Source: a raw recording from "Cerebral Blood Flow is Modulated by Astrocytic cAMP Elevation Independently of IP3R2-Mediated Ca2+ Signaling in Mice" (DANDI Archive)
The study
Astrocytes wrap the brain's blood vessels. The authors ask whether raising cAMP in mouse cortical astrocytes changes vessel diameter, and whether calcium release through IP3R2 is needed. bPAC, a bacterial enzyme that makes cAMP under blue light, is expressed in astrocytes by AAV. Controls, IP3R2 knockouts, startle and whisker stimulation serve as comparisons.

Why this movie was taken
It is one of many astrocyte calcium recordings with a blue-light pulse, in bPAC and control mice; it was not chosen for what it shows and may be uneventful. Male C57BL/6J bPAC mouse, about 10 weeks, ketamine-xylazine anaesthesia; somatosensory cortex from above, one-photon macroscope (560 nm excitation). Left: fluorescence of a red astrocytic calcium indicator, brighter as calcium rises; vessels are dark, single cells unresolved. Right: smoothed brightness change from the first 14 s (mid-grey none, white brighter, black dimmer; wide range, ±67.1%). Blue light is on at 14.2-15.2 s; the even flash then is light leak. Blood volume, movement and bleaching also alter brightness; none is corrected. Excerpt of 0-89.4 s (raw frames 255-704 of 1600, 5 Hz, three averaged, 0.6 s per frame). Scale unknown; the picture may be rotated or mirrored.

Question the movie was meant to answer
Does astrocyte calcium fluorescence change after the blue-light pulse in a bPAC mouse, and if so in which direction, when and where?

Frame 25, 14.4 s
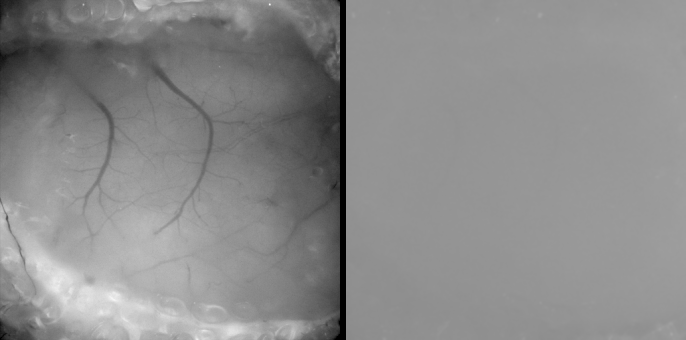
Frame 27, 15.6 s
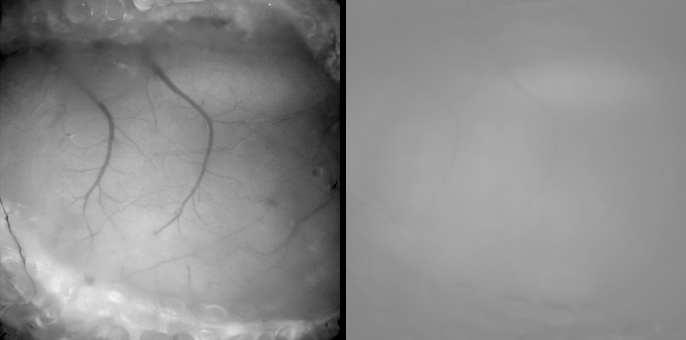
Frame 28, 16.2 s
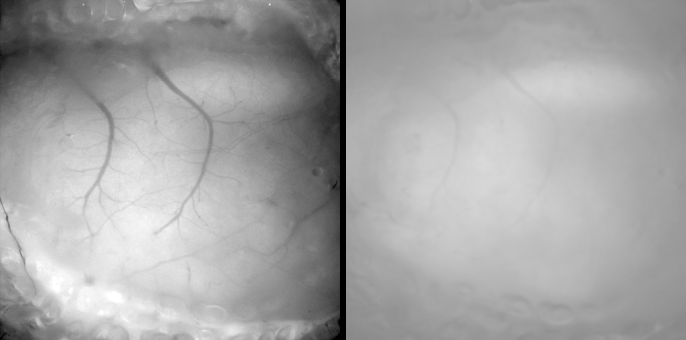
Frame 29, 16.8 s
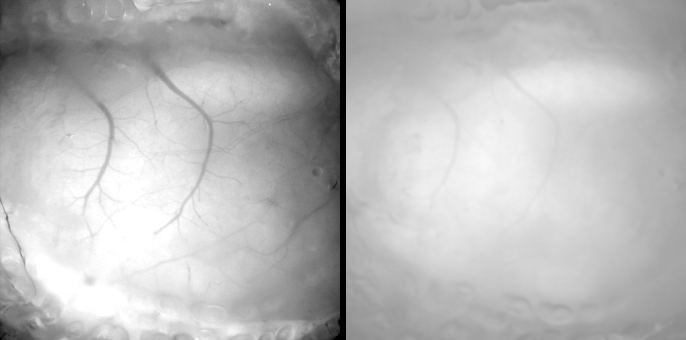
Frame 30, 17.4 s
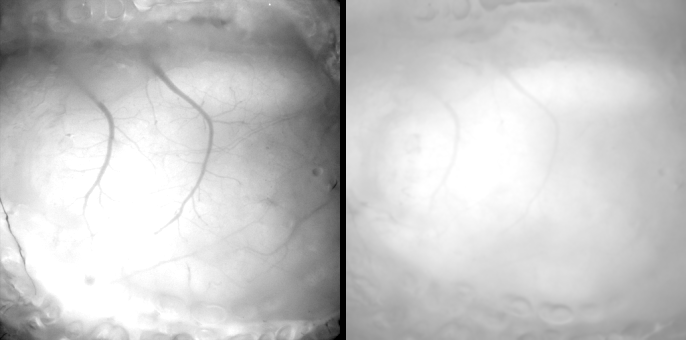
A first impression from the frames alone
Very fast, near-synchronous astrocyte calcium surge that keeps growing after light-off in an anaesthetised mouse. Seen: at 15.0 s the margins lose about a third of the flash, as expected if the light covers only part of that averaged frame, while central cortex keeps nearly all of its 11%. A few percent therefore exceeds the leak within about 1 s of light onset. The signal then goes to 22% (15.6 s), 44% (16.2 s) and nearly 60% (16.8 s). Centre, patch and weaker cortex rise in place at almost fixed proportions, with no front resolved at 0.6 s. Established: ketamine-xylazine suppresses spontaneous astrocyte calcium activity, and PKA can sensitise IP3 receptors in other cells. Inference: cAMP made in every cell at once probably triggers release, and the steepening suggests calcium feedback on store channels. How cAMP opens stores this fast without an obvious Gq agonist is unexplained. It may act on resting IP3, or first cause release of a transmitter or ATP that then acts on Gq receptors.

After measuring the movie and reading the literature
Light-made cAMP quickly lifts astrocyte calcium signal
In five of five recordings from anaesthetised mice carrying a light-driven cAMP enzyme in astrocytes, a brief blue flash was followed by a calcium-indicator rise across the imaged cortex that peaked about 3 to 5 seconds after light-on and then faded, while the single control recording stayed flat.

Missing tests come first. Only one control could be opened, and nothing shows that its indicator works. No knockout, unstimulated bPAC run, cAMP reading or drug was available. The mechanism is therefore untested.

What is seen is robust. In this mouse the cortical centre goes from 10.8% (mostly light leak) at frame 26 to 21, 43 and 58% in the next three frames. Unclipped cortex peaks 4.6 s after light-on and halves 5.3 s later. The image does not move. Across recordings, 5 of 5 bPAC movies from at least two mice brighten, with peaks 3.3-4.6 s after light-on, and 0 of 1 control does (-0.5%). Growth in the dark rules out leak and makes indicator photoswitching unlikely.

The speed claim needs narrowing. A signal above leak within about 1 s of light-on is clear in 2 of 4 one-second bPAC recordings; in the other two it is within the 1% error of my correction. All four are rising by 15.6-16.2 s.

The rise is near-synchronous but not perfectly so. Half-rise differs by 0.3-0.4 s across cortex and comes earlier where the response is larger, in 4 of 4. A gradient of light or enzyme would do this; neither was measured. Three-frame averaging blurs onset by about 0.3 s, and smoothing plus one-photon scatter spread signal sideways, so they could hide cell-to-cell delays or a very fast front. They cannot create the rise, which spans many frames and is absent from the control processed the same way. The excerpt starts at raw frame 255, so earlier stimulation was not seen.

The first reader's mechanism is partly supported: the bPAC-control contrast favours cAMP as trigger. The steepening lasts one step and does not show calcium feedback. IP3-receptor sensitisation is plausible, since receptor-free cAMP releases calcium in Gq-primed cultured cells; yet olfactory-bulb astrocytes raise cAMP through beta receptors without calcium. A mislabelled cAMP sensor remains possible.

A 3 s pulse in the same mouse gave about 1.6 times the 1 s response with the same peak time, but a longer tail. Two equal pulses differ likewise, so adaptation is a suggestion from one pair.

The nearest paper I opened (PMC8019746) used a Gq opsin, with onset 2.8-5.7 s. Here 20% is reached at 1.7-1.8 s in two recordings and not reached in the unclipped area of two others. The source paper (PMC12260423) was not open; its title and design make it nearly certain that this response is reported there. What may be left is the timing, which needs unclipped 5 Hz data.

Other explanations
1. Light leak: explains most of frames 25-26 only. Control returns to 0.4% at frame 27. Under 1% for the main rise.

2. Blue-light photoswitching: mApple-type red indicators brighten under blue light (PMC13167472). It should start with the light, not grow for about 3 s in the dark, and the control shows none; but that needs the control to carry the same indicator, unverified. About 4%.

3. A red cAMP sensor under a wrong label (Pink Flamindo, 567/590 nm, PMC5544736). For: indicator named only generically; rise tied to bPAC; even the control contrast would fit. Against: metadata says calcium; half-decay 4.0-5.3 s after the peak seems short for bPAC cAMP (established knowledge, not checked here). About 8%.

4. Blood volume, movement: shifts at most 0.05 px at the sampled frames of the main movie; dilation should dim tissue, and a 17-57% brightening is too big. About 2%; may shape the late undershoot.

5. Direct action of light or heat on astrocytes: seen with strong light in opsin-negative astrocytes (PMC8019746). Against: the one flat control. About 4%.

6. Route through released ATP, transmitter or neurons: downstream of bPAC, compatible with the main explanation, not excluded; 25-30% as part of the mechanism.

7. Wave from one site: no front beyond a 0.3-0.4 s centre-to-edge gradient, below the 0.6 s frame; about 5%.

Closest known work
Nearest opened: PMC8019746 (passages read). One second of blue light on cortical astrocytes with a Gq opsin raises calcium with onset 5.71 s (0.1 mW) or 2.76 s (1 mW), defined as 120% F/F0. Same: brief light, large transient, anaesthesia. Differs: Gq not cAMP; urethane, two-photon cells; light dose. Here a 20% rise is reached 1.81 s (117) and 1.67 s (042) after light-on, while 041 and 116 do not reach 20% in the unclipped area, so "faster" holds in 2 of 4 one-second recordings. Left as possibly new: a cAMP trigger acting on a similar or shorter time scale, if the source paper does not already say so.

PMC12260423 (source paper; tried, not open): almost certainly holds the group result.

PMC11372221 (passages read): forskolin gives calcium in Gq-primed cultured cells, possibly by IP3-receptor sensitisation; not astrocytes in vivo, and cAMP-dependent calcium lacking in one primary cell type.

PMC10487464 (passages read): same group, Gq opsin and endfoot calcium; no bPAC.

PMC12554215 (passages read): DdPAC in cortical astrocytes; LTP independent of IP3R2; no such calcium trace in the passages.

PMC13355343 (passages read): beta receptors give cAMP without calcium in olfactory bulb astrocytes, which speaks against a general cAMP-to-calcium link.

PMC6981284 (passages read): noradrenaline, calcium by alpha1, cAMP by beta.

PMC5544736 (passages read): bPAC raises cAMP quickly in HeLa cells.

PMC13167472 (passages read): photoswitching of red indicators.

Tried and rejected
Went against the reading or limited it: frame-26 excess is not above error in 041 and 116. The fixed leak ratio over-subtracts about 1% in the control. The 3 s pulse does lengthen the tail, so my earlier wording that decay was "scarcely changed" is withdrawn. The 117/116 ratio rises from 2.6 to over 5 with equal pulses, so shape varies with size without any dose change. F0 of 117 is 1.25-1.75 times that of 116 in the same mouse, most in central cortex: excitation, resting signal and expression cannot be separated, so amplitudes were not compared as biology. The slow fall below baseline is partly shared by the control.

Rejected measures: the 119 half-rise map (leak overlaps the rise), half-rise in clipped blocks (biased early), and the peak-normalised control trace (no peak). All ten searches were used; none returned the source paper.

